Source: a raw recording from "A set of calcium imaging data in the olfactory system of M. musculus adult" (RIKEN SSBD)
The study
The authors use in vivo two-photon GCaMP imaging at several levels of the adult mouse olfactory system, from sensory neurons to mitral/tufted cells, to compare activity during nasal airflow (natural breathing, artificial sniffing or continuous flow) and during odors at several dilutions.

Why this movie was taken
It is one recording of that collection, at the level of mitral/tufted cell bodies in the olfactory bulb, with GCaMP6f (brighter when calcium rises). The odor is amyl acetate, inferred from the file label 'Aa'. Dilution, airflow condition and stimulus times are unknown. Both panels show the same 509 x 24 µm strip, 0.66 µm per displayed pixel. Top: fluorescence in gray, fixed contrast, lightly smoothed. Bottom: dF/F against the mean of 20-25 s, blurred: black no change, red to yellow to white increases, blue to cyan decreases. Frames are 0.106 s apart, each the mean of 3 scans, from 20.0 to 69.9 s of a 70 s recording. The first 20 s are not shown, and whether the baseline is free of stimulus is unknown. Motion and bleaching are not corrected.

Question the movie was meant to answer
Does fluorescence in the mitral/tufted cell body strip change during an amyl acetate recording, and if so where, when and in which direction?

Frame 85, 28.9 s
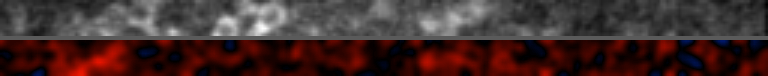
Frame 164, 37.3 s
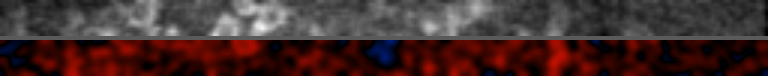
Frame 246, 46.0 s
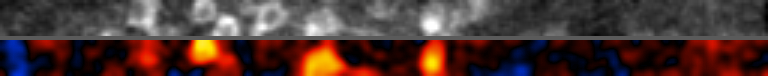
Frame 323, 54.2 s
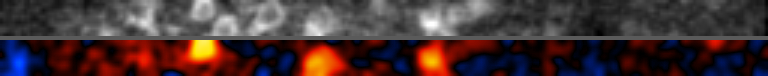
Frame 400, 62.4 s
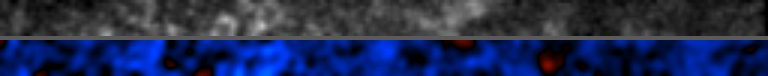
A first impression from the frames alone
Output cells sharing one sniff phase split into two groups about 0.22 s apart once the response begins. Measured in the notes: within the 0.60 s beat the early sites crest together and the two slow somata crest about 0.22 s later, cycle after cycle, although all shared nearly one phase beforehand. The lag is about a third of a cycle and about two frames. Neighbors only tens of micrometers apart take different phases. Established: mitral cells tend to fire later in the sniff than tufted cells in anesthetized mice, but latency alone does not identify the type. Inference: odor input plus inhibition separates two output channels that airflow alone drives together. Slower calcium handling in strongly active cells could also delay a crest.

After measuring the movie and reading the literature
Two odor-recruited cells peak late in each sniff
During one odor response, two nerve cells in the mouse smell center peaked about a quarter of a second later in each sniff than three neighbors, but before the odor their own rhythm was too weak to tell apart from background glow, so whether they changed timing is undecided.

Whether the two late cells changed their timing when odor arrived cannot be decided from this movie. Mitral and tufted cells carry the output of the olfactory bulb, and their activity follows the sniff. The first reader reported that they share one sniff phase until an amyl acetate response begins, then split into early and late groups.

The late crest is real in the two cells named. A 1.665 Hz clock was fitted to 20-66 s; the rhythm stops near 67 s, as artificial sniffing would (inference). While the response lasts, both somata crest 237 and 241 ms after three early sites over 16 sampled cycles, and 258 and 263 ms after neuropil subtraction. Their rhythm exceeds that of all 81 overlapping cell-free control discs and holds in both halves of the window. In-plane motion at the sniff rate is at most about 0.05 µm; axial motion could not be tested. Slow calcium handling fits poorly: the brightest site stays early, the small ring brightens and moves earlier, and one late cell drifts later as it dims.

The shared phase beforehand is not established. The two dim somata then carry a rhythm of amplitude 17, no more than the 20-25 of the neuropil, at almost the same phase. Subtracting the full background leaves 5-8 units, crested late. Weights estimated independently, 0.35-0.67, point the other way: at weights 0.3-0.5, 7-11 units remain, crested early, which would favor a true switch. Yet cell-free discs leave remainders of the same size, median 5.7 and up to 16.7. Emergence from background is slightly favored (about 0.55 against 0.35).

Nor are there two clean groups. The four other sites that exceed every baseline control disc already crest at 101-266 ms in local contrast (96-203 raw). During odor 6 of 10 sites lie at 88-181 ms, the large ring at 262, the two late somata at 363 and 379, and a weak site at 441. The clearest shift in a cell with its own baseline rhythm is the small ring's advance, 203 to 121 ms raw.

The cause is untested. Cell type, inhibition and shared input would need depth, labels, a sniff trace, raw scans and repeats; the two late cells' common slow course is only a hint.

The nearest paper opened, PMC7378796, already describes diverse sniff phases, weak baseline locking of most mitral cells and odor-evoked phase advance. What is left is one example of it. The probable source paper could not be read. The useful caution is that a dim cell can borrow the phase of its background until it becomes active.

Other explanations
1. True early-to-late switch of S1 and S2. For: raw phase moves from about 100 to 350 ms in 2 of 2 somata; with independently estimated weights 6.6-11 units stay early in baseline. Against: that size lies within the cell-free disc range (90th percentile 10.8, maximum 16.7), and weight 1 gives a late remainder. Probability about 0.35. Not excluded.

2. Slow indicator kinetics in strongly active cells. Against: the brightest site (mean 729) crests early and hardly moves (96 to 108 ms); the small ring brightens and moves earlier; raw S1 lag grows from 339 to 386 ms as fluorescence falls. One extra one-pole stage adds at most 90 degrees (150 ms); early-site decays of 0.36-0.68 s, upper limits because they include firing decay, already use about 75-82 degrees, leaving about 20-25 ms (linear-model inference). If the true early-site decay is faster, more extra lag is possible, up to under 150 ms, still short of 240-260. Probability about 0.03.

3. Brain motion in step with sniffing. Against: in-plane shift at 1.66 Hz is at most 0.07 px; the late rhythm follows soma brightness (r 0.76 S1, 0.55 S2), not gradients (|r| up to 0.14). Axial motion was not testable. Probability about 0.04.

4. Mitral versus tufted identity. Untested: no depth or label, and published calcium timing overlaps between types. A version of the best explanation, not an alternative.

5. Odor-evoked inhibition separating two channels. Untested: two early sites fall below baseline after odor, which sensory adaptation could also give; nothing shows that inhibition sets the phase.

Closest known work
Nearest: PMC7378796 (opened in passages). GCaMP6f imaging of mitral and tufted somata in anesthetized and awake mice, with neuropil subtraction. Without odor under anesthesia tufted cells peak with a clear mode near 280 ms after inhalation, while only 17.8% of mitral cells lock significantly, with broad peak times; mitral cells are said to use odor-evoked phase advance. Same: diverse sniff phases, many cells with little baseline locking, a cell that advances. Different: natural sniffing, and no paired display of neighbors across odor onset in the passages read. Left as new: only this one example, of two late cells beside an advancing one at 1.66 Hz.

PMC6597857 (opened in passages): artificial inhalation with GCaMP6f; diverse, overlapping latencies of mitral and tufted cells in one field of view, even among sister tufted cells. Different: inhalation at 0.25 Hz, not 1.66 Hz cycles across odor onset.

PMC12236928 (opened in passages): early- and late-activated glomeruli and their M/T cells; cells of one glomerulus respond alike in awake mice; cites earlier work on sister cells differing in phase. Different: awake, responses aligned to the first inhalation.

PMC3610170 (opened in passages): sniff-modulated M/T population imaging; no matching phase split in the passages read.

PMC5890244 (search result only): temporally diverse sister M/T responses.

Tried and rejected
Tested and not supported as the cause of the late crest: neuropil (weights 0-1), blur from neighbors (5-px core discs: S1 372, S2 332 ms raw), chance oscillation (off-frequency fits; 81 control discs), in-plane motion, brightness-dependent delay, a few stray cycles.

Could processing have made it? Frames are means of 3 scans and apply one clock to all pixels; a 36 ms scan cannot give 240 ms between sites. At 5.7 frames per cycle crest shape is coarse, so lags come from sine fits. Display smoothing and out-of-focus light can lend dim somata the background phase, and may have produced the shared phase before odor. The first 20 s are missing.

My own first reading, that the pre-odor remainder is already late, was weakened by a check: independent weights of 0.35-0.67 make it early, and control discs leave remainders as large. It is withdrawn.

Not established: one shared phase before odor, and a clean two-group division. A first motion script failed on an argument error and was rerun. Searches 6, 14 and 19 did not find the source; searches 13 and 23 on sister-cell phase and 24 on neuropil gave leads only.

